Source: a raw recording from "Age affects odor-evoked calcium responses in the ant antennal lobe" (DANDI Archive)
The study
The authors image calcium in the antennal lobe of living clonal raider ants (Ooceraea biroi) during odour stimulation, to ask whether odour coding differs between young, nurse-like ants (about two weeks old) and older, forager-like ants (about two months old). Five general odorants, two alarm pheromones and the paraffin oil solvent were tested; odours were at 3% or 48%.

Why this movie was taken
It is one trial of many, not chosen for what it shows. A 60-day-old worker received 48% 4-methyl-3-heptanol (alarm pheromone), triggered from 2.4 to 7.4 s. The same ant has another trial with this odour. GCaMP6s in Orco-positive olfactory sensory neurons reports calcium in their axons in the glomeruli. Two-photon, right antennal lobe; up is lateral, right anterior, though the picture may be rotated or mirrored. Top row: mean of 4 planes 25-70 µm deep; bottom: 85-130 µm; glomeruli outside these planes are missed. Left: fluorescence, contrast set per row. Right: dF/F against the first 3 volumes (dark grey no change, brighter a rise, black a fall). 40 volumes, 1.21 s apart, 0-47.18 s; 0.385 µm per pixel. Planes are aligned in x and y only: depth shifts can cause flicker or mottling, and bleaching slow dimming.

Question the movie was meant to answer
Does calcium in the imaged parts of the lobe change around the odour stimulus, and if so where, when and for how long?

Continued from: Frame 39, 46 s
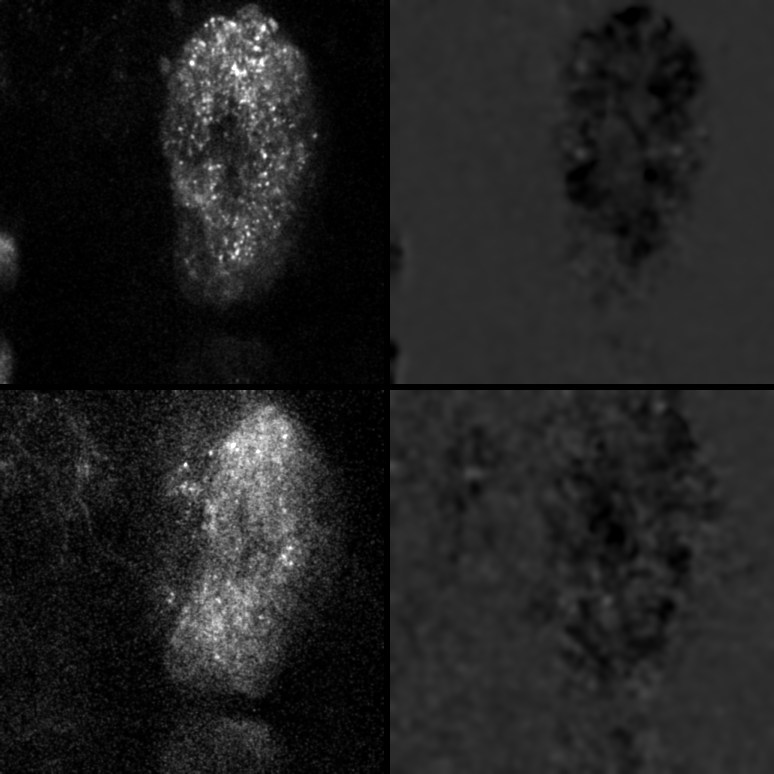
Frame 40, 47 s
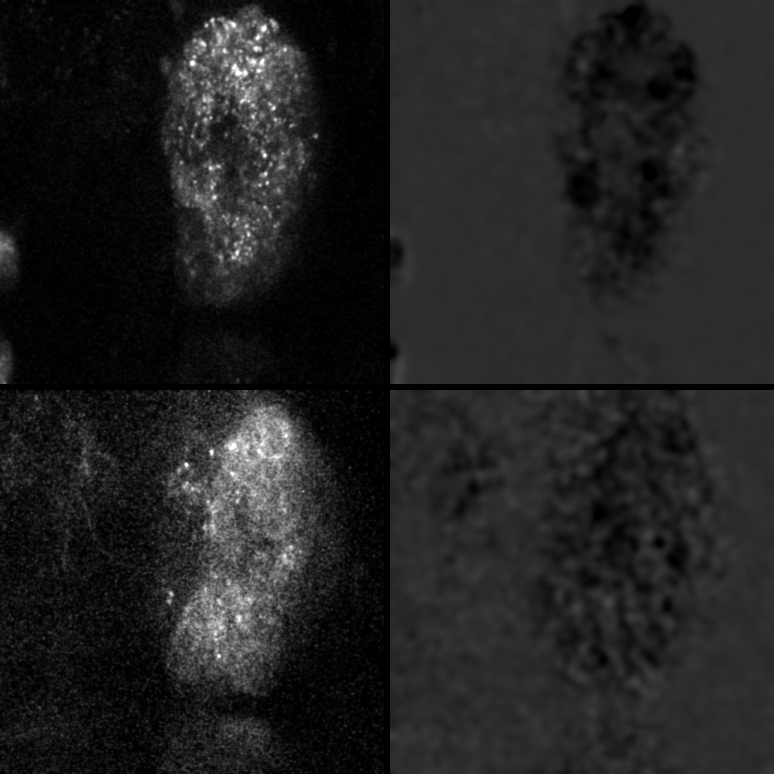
The receptor neurons end the trial close to baseline, nearly 40 s after the odour trigger closed, with only a trace of the near patch left beside the gap. The brain shows no clear new shift in this last volume: the lobe and the structures outside it keep nearly the same position as at 46 s. The deeper terminals and rounded, glomerulus-like outlines may look a little sharper and the dim core more finely mottled, but such differences are no larger than usual between successive volumes. The branched fibre outside the lobe stays slightly below baseline, and the shallower lobe keeps its dim flank patches, probably from residual displacement plus bleaching.

The near patch and its partner across the gap first rose as odour delivery ended, and both do so again in this ant's other trial with the same odour but not in its ethanol trial. A sparse pheromone response is therefore the best reading of this trial: input to one or a few glomeruli that outlasts the odour and has now almost gone. How long it truly lasted stays uncertain because the tissue moved.

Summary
In the antennal lobe, Orco-positive receptor neurons bring odour signals from the antenna to glomeruli, and GCaMP6s reports calcium in their axon terminals. The terminals were at rest at 0 s and still showed no rise at 2 s, as the alarm pheromone was triggered. A sparse response followed. From about 7 s a patch 8-10 µm across at the deeper lobe's medial end, beside the gap, rose, its fluorescence up about 40% by 8-10 s; a facing patch across the gap rose almost in step. Both stayed raised through 30 s, nearly vanished at 31 s as the brain jumped, returned at about half strength at 34 s, and had almost gone by 47 s. A weaker rise, beside the deeper bright terminals, built from about 10 s and peaked near 18 s, and a small spot at the lateral end of the shallower lobe rose briefly from about 7 s. Meanwhile the brain shifted at 15-18 s into a new position, held it until 30 s, and swung back at 31-34 s. Tissue outside the lobe moved again at 41-46 s. Much of the lobe dimmed patchily, probably through movement and bleaching.

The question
Yes, locally: there is no strong or widespread rise, but one or a few glomeruli probably respond. The near patch in the deeper planes and its partner across the gap start at about 7 s, some 5 s after the trigger, while the lobe is nearly still and the gap's edge stays in place. The same pair rises at the same time in this ant's other trial with this odour and is absent in its ethanol trial, so movement alone is unlikely. The weaker rises by the bright terminal cluster and at the lateral end of the shallower lobe also recur in that trial, with less certainty. The response outlasts the odour by more than 20 s here. Its true duration is uncertain, because the 18-30 s position may have enhanced it and the 31 s jump masked it; in the other trial the near patch fell to half by about 17 s and near baseline by about 25 s. Glomeruli outside the planes would be missed.

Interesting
1. The two patches facing each other across the gap rise and fall closely together. If the gap is the midline, they may be matching glomeruli of the right and left lobes, both receiving pheromone input. Confidence that they report calcium is good; that they are a left-right pair is a guess. Imaging both lobes whole, and stimulating one antenna at a time, would test it.

2. A roughly glomerulus-sized area on the shallower lobe's flank dims from about 5 s and is dark at 13 and 34 s. Odour or presynaptic inhibition could lower spontaneous firing there, but a similar area dims in the same ant's ethanol trial, which favours drift and bleaching. A longer baseline, depth-corrected imaging and a solvent trial would help.

3. The brain moves between two positions, changing at 15-18 s and again at 31 s. Muscle contraction or haemolymph pumping is likely, but a link to alarm arousal is a guess, since the clear shifts begin well after the odour. Filming the body or recording muscle activity across pheromone and solvent trials would test it.

